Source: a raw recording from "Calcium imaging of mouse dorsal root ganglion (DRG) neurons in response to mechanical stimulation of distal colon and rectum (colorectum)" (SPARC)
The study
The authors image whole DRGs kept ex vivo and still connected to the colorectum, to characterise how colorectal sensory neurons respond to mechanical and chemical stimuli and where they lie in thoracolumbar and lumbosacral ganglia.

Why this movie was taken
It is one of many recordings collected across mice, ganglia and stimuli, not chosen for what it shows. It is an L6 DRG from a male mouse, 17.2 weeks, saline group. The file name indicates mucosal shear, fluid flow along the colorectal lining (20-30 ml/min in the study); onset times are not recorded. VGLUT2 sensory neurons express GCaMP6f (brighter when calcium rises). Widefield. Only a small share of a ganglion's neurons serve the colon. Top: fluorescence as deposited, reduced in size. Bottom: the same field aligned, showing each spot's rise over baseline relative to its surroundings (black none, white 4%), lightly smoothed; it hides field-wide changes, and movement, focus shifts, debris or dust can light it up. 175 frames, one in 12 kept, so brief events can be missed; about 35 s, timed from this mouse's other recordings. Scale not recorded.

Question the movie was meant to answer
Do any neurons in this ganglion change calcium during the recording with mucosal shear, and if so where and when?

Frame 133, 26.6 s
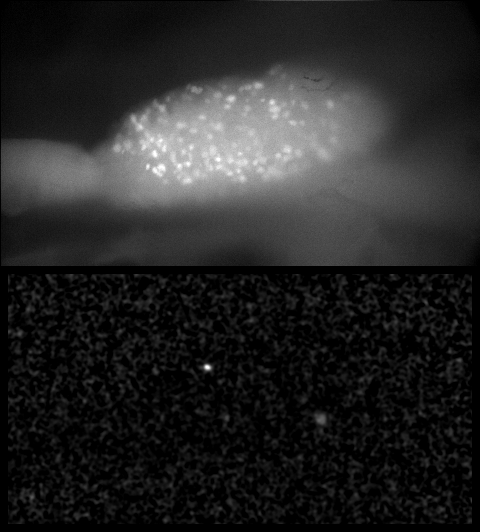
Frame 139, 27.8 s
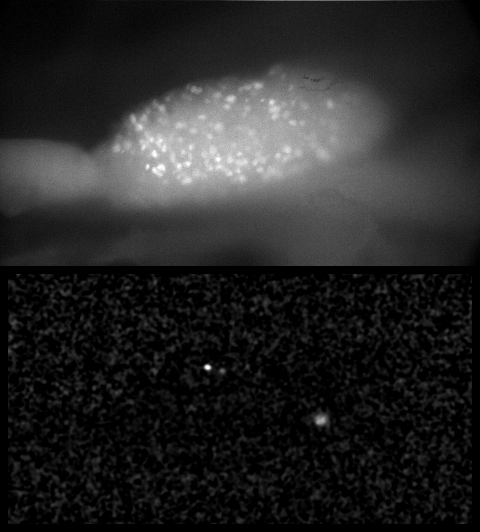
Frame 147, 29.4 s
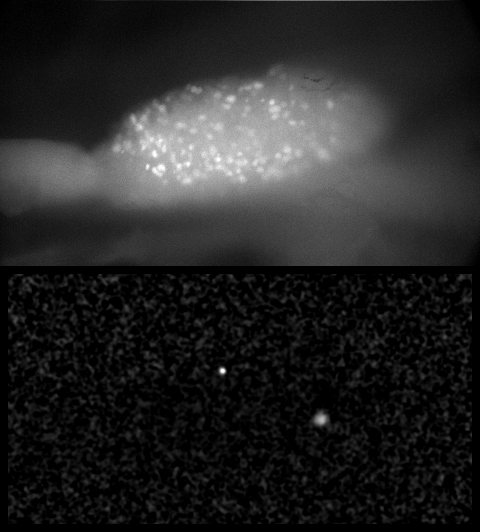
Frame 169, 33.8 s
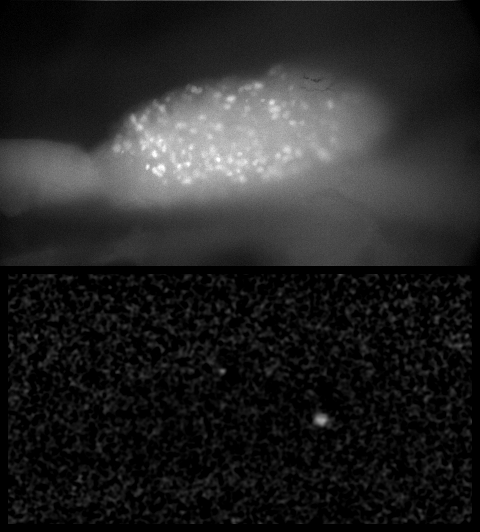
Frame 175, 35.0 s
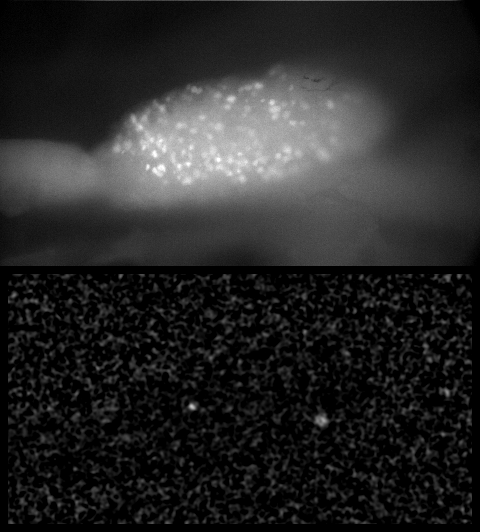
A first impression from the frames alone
The active set changes over: cells that are weak or silent early carry the late activity around the second tissue shift, while the second neuron stays silent. Seen: the second, third and dim upper-margin cells dominate about 4-17 s and are largely lost by 18.5 s. The lower-side neuron becomes sustained from about 26 s. The neighbour appears at 27.2-27.8 s and is near the top of the display scale at 29-30 s. The second neuron does not return. The ganglion starts to move back just after 26.6 s. Inference: this could be a separate 'off' or after-response group, with endings excited by falling pressure, fluid leaving or rebound contraction, as opposed to an 'on' group at flow start. Against a simple off-response, the first and lower-side cells start slightly before the shift, and the lower-side cell also had a modest rise at 22.3-23.9 s. Spontaneous firing is therefore still open.

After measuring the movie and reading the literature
Late-firing ganglion cells are not proven 'off' cells
In a mouse sensory ganglion attached to the colon, two nerve cells that were silent early do light up near the likely end of a fluid-flow stimulus, but one of the two starts before that end and neither did so in three other recordings of the ganglion, so a special 'off' response is not shown and the cause stays untested.

First, what is missing: the claim of an 'off' group needs a same-plane shear repeat, a logged valve or pressure signal, and a no-flow control. None exists in the movies available, so the cause is untested.

The changeover itself is real in this trial. In the as-deposited fluorescence the neighbour goes from 0.1% (5-17 s) to 6.2% (28.5-30.2 s) and the lower-side cell from 0.1% to 3.0%, while the second neuron falls from 5.5% to nothing; 150 control spots change by 0.0 +/- 0.2%. The tissue sits in the same place at 0-4 s and 28.5-30.2 s, and the late cells appear only in the second period as compact discs, so movement is unlikely. The processed panel did not create the changes; sampling one frame in 12 blurs onsets but cannot make rises of 2-4 s. The early group is less tidy than described: 2 of 4 early cells checked are largely lost by 18.5-22 s, and 6 of 13 cells exceed 1% before the first tissue step.

The on/off grouping is not supported. Only 1 of the 2 late cells, the neighbour, starts after the second step; the lower-side cell starts at 21.9 and 25.5 s, before it. The two cells fire in 1 of 4 recordings of this ganglion. Neither responds to release of distension in the same plane, and the lower-side cell is visible but silent in the other shear run. The neighbour's silence there is weak evidence, because the strong first neuron is also invisible at that depth. A third late cell, (192,141), fires at other times in other runs.

Measurements against my reading: 5 of 13 cells have an onset within a second of the second step (p=0.014), although p ranges from 0.014 to 0.15 with threshold and the other shear run shows 1 of 16. A colon contraction or pressure change could do this; the colon was not filmed. The second neuron is silent after the end in 4 of 4 recordings, but it starts about 1 s before the step here and has pre-stimulus onsets in one distension run, so it is not strictly stimulus-locked. Irregularity of the two late cells is inferred, not shown.

The nearest papers opened are the source paper, which sorts cells by distension and shear and says nothing on offset in the text read, and PMC11017743, which reports about 10% of neurons spontaneously active in control mice. What is left is the unreplicated timing of one cell. My reading: ongoing or irregular firing beside one responsive, adapting cell (about 50%), a shared late event (22%), delayed recruitment (17%), a true off response (8%).

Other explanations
1) Shared late mechanical event, e.g. colorectal contraction or pressure change (about 0.22). For: 5 of 13 onsets around the step, several at 25.5-26.5 s just before it. Against: threshold-dependent, single trial, 1 of 16 in the other shear run (p=0.85), 0 of 10 and 0 of 10 at distension end. Colon not filmed.
2) Delayed recruitment by flow (about 0.17). For: lower-side cell begins at 21.9 s, in presumed flow; a different cell (302,85) begins at 20-21 s in the other shear run. Against: neither cell repeats; the neighbour starts after the step.
3) True off/after-response (about 0.08). For: neighbour starts about 0.6 s after the step. Against: 1 of 2 late cells precedes the step; 0 of 2 respond to release of distension in the same plane; lower-side cell silent in the other shear run; onsets in the 3 s after the step are no more than chance (3 of 13, p=0.46). The neighbour's silence in the other shear run is weak evidence: the first neuron, 10.9% here, is 1.1% there.
4) Movement, focus, dust or mixing of an out-of-focus cell (about 0.03). Against: same position without the signal at 0-4 s; compact discs.

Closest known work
Nearest opened: PMC7991386 (opened) - same preparation and stimuli; four classes by stimulus type; no offset class in the text read. PMC6513768 (opened in part) - same lab, 791 afferents, shear 20-30 mL/min, 27 s recordings, typical shear response in Fig. 3C; same method; nothing on off or spontaneous firing in passages read. PMC11017743 (passages read) - in vivo L4 DRG, GCaMP6s, about 10% of neurons spontaneously active in control mice; same phenomenon of unstimulated calcium transients, but a different ganglion, in vivo and not colonic. PMC3791392 (not opened, abstract only) - stretch-activated firing of mouse rectal afferent endings. Searches for gut off-responses gave no direct match; they cover titles and abstracts only. What is left as new: only an unreplicated single-trial timing of one cell, the neighbour.

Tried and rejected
Movement, focus, bleaching, display scaling: rejected. Registration showed half-pixel peak-locking from about 6 to 26 s with two methods, so shifts are used only for step timing and rest positions. Lyr1 shear as the simultaneous second plane of this trial: rejected on (192,141), r=0.01, though the second neuron gives r=0.66. Neighbour = Lyr1 cell (219,109)? 5 px off while adjacent cells match within 1 px, so probably different; if the same, it fires at 3-5 and 10-13 s. Clustering tests: onset at stimulus start in main 2 of 13 (p=0.5; 5 of 13, p=0.04 at threshold 1.0%); other shear 5 of 16 (p=0.02); scan over all 2-s windows in main p=0.18, 0.06, 0.005, 0.62, 0.90 by threshold, so no robust synchrony. T12 shear: a single transient at 25 s in one cell, another starting at 18 s, no clear second step. Other mouse L6: anti-phase traces active between distension steps may reflect an off-type pattern or tissue position; not separable, not used.

